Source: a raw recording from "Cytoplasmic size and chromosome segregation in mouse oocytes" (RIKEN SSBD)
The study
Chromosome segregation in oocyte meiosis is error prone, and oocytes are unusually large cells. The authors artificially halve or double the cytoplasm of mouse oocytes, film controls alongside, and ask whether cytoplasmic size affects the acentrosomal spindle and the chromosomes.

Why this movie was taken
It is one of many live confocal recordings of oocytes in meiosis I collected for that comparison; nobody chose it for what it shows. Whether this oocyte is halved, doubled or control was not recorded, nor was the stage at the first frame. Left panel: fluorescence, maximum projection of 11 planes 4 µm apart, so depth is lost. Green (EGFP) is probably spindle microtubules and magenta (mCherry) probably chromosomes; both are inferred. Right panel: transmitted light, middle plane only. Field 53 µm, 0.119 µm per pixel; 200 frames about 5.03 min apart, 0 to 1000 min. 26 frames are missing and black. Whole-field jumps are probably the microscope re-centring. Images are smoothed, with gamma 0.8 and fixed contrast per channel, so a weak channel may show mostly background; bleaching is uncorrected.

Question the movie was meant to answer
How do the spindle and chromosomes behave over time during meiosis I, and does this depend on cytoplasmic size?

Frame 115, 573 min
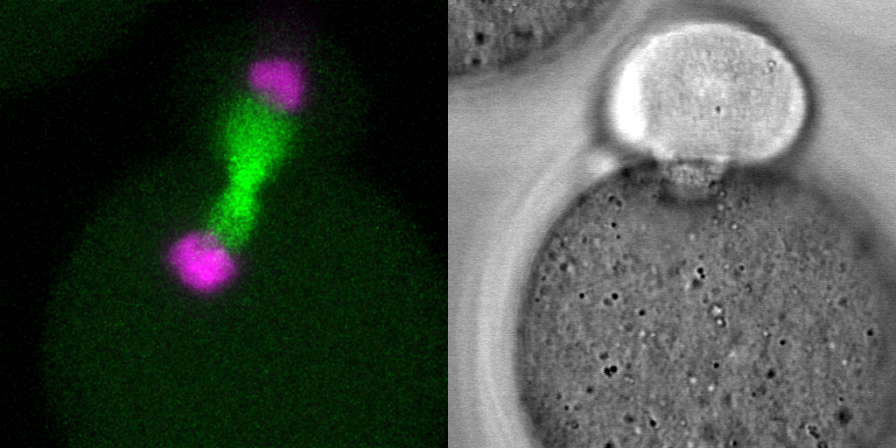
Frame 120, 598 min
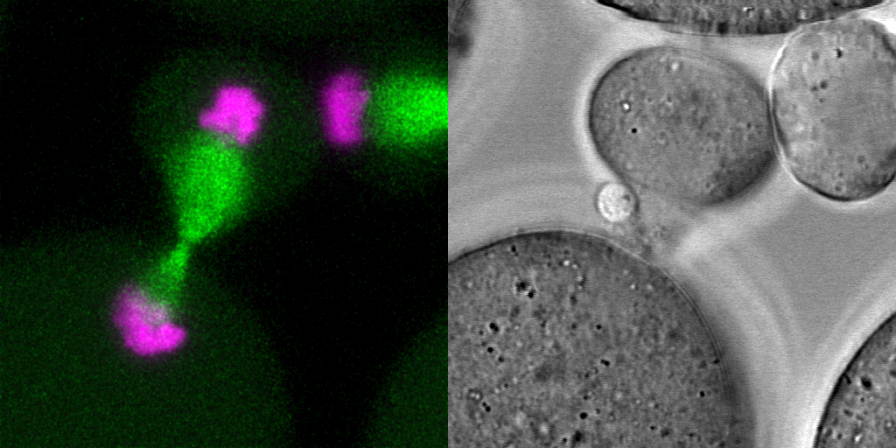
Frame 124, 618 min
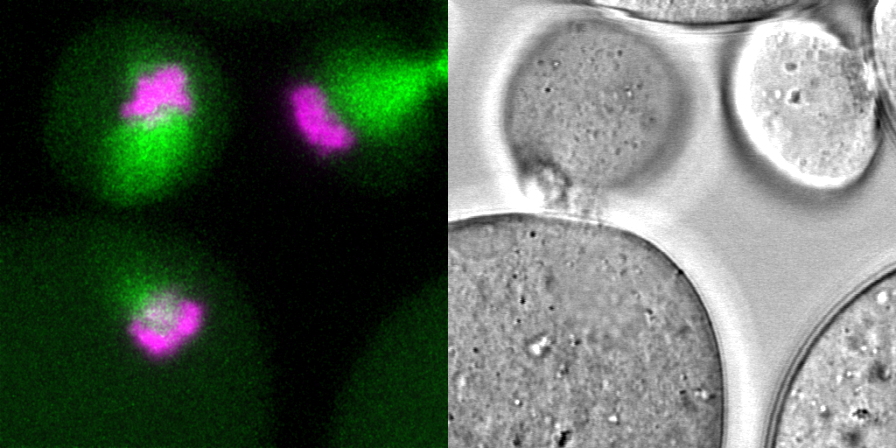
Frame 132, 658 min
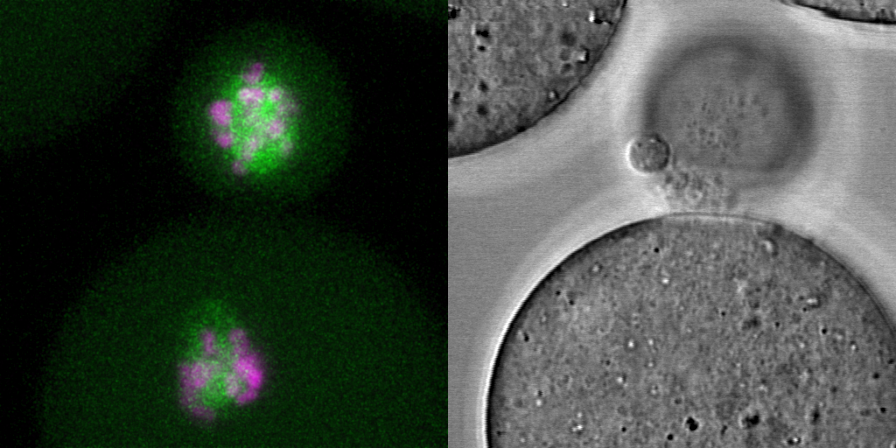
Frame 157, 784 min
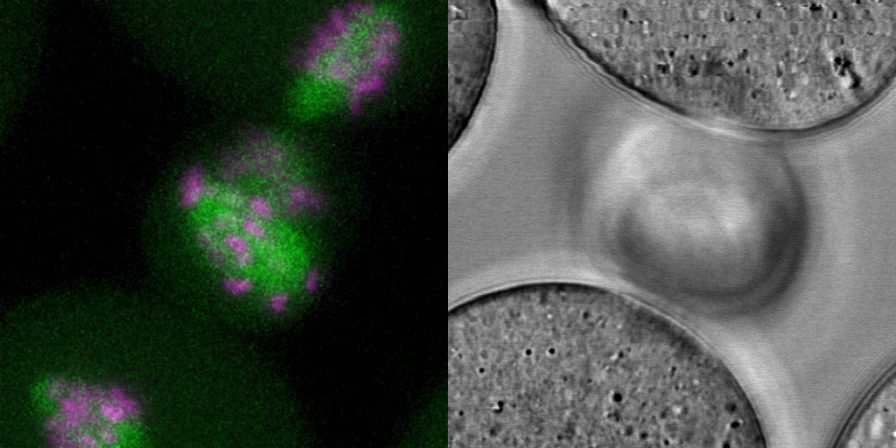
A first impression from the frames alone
The neighbour may have spent about 2.5 h in telophase I on one thin bridge, rather than dividing 2.5 h later. Seen: at 598-628 min a small cell of polar-body size already lies beside the first polar body. It has a compact chromosome set at one end of a microtubule cone, which tapers to a bright point by 618 min. At 739 min a very bright microtubule mass sits in about the same place, next to an oocyte. At 769 min a small cell there is still bridged to that oocyte, and both chromosome sets are compact. Inference: if this is one pair, its anaphase came close to that of the first oocyte, but the bridge and the compact telophase-like chromosomes lasted at least 150 min, against roughly 15 min for the first oocyte's thin bridge. This would change the summary's statement that the neighbour finished meiosis I later because it ran later. A prolonged low-CDK1 state, slow cyclin B1 re-accumulation or failed abscission could cause it. The small cell is out of view for much of 633-739 min, so its identity is unproven.

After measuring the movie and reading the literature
Two neighbouring divisions were mistaken for one
The apparent two-and-a-half-hour bridge between a neighbouring egg cell and its small partner is most likely two separate divisions: one small cell was tied to an oocyte on the right, and a different oocyte above divided about an hour after that cell was last seen.

One test cannot be run: the small cell seen early is out of view after 643 min, so nobody can follow it to 769 min in this recording. The case below rests on geometry.

The first reader asked whether a neighbouring oocyte spent about 2.5 h in telophase I, joined to its polar body by one thin bridge. The pieces are real. At 593-643 min a small cell beside the first polar body carries compact chromosomes on a tapering cone. At 709-749 min there is a bright microtubule mass at the field corner, and at 769 min a small cell is bridged to the oocyte above.

I removed the stage jumps using the outlines of three oocytes, whose triangle stays fixed wherever the fits are good. The upper oocyte bridged at 769 min is therefore the one already there at 593 min. In 11 of 11 early frames the cone misses it by at least 6.5-11 µm and points right. The constriction is in view in only two frames. In both, the microtubules narrow, then widen and brighten again at the edge of another oocyte.

A matched box over the later bridge site in the upper oocyte is dark in 12 of 12 frames to 653 min. From 709 min it holds bright microtubules, and at 769-785 min chromosomes. This has a limit: the same box goes dark again by 795 min because the chromosomes move within the oocyte. Early darkness shows no bridge at that site, not an oocyte without chromosomes. The 709-739 min mass also saturates more than the early cone ever does (474 against at most 76 pixels), as the first oocyte's midzone does only 15-35 min after anaphase. From this I infer anaphase at about 690-700 min. Depth and expression may differ, so the time is approximate.

The late pair separates at 774-784 min, about 75-95 min later. In 4 of 4 fully seen divisions, one here and three in other movies, the bridge lasted about 78-105 min. None approached 150 min.

Against this reading, the two small cells lie within 10 µm of each other's place, and later fields show only two small cells. A maximum projection of a 40 µm stack could hide a link above or below; it also makes separate cells look joined, which with field clipping explains how two divisions came to look like one.

I conclude that two oocytes divided at different times (about 92%). Why is untested. PMC10654508, the nearest paper opened, notes that oocytes do not enter anaphase I in synchrony. Nothing here is new. The source paper could not be opened; its abstract does not treat this.

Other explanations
1. One pair, U with S1, in telophase at least 150 min (about 4%). For: S1 and S2 are alike in size and place, and the gap is partly unobserved; U's chromosomes could have sat elsewhere in U. Against: cone points away from U and narrows at R; saturated midzone appears later, not earlier.
2. S1 and S2 are the same cell, bridged to R early and only lying over U's own bridge later (about 3%). For: position. Against: S2's cone runs to chromosomes in U at 769 min, and both sets loosen together at 774-784 min. This too would not be one 2.5 h bridge to U.
3. Alignment, projection or depth error (about 1%). A projection can hide a link above or below U, or drop parts of U outside the 40 µm stack. The box test survives 15 px shifts, but it cannot see outside the stack.

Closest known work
PMC10654508, opened (passages), nearest: normal telophase I and midbody in live mouse oocytes. Same: microtubule bridge before abscission; late telophase I at 02:20 and a metaphase II spindle at 03:00 in its live example; it states that oocytes do not enter anaphase I synchronously, which is the ordinary explanation here. Differs: different labels; its example reaches late telophase later than the 78-105 min bridge loss here. Left as new: nothing.
PMC6168559, opened (passages): anaphase I spindle migration and polar body protrusion; no bridge lifetime in the passages read.
PMC10979585 and PMC4652202, abstracts only: KIFC3 and Cep55 at the telophase I midbody.

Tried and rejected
- Free circle fits failed where touching cells merge; replaced by gradient-direction fits and a joint rigid fit.
- Position alone cannot separate S1 from S2 (overlap within about 10 µm).
- Peak brightness alone is not decisive (near 240 in both); whole-frame saturation counts in a check mixed S1 with the first pair, so S1 was recounted alone: 0-76 px.
- My earlier statement that S1's cone was simply fading is dropped; it fluctuates before falling after 629 min.
- Not run: unbroken tracking of S1, R's chromosomes, cyclin B1 or CDK1 readout. All are outside this recording.
- A bright spot on the far right at 940 min was not followed.

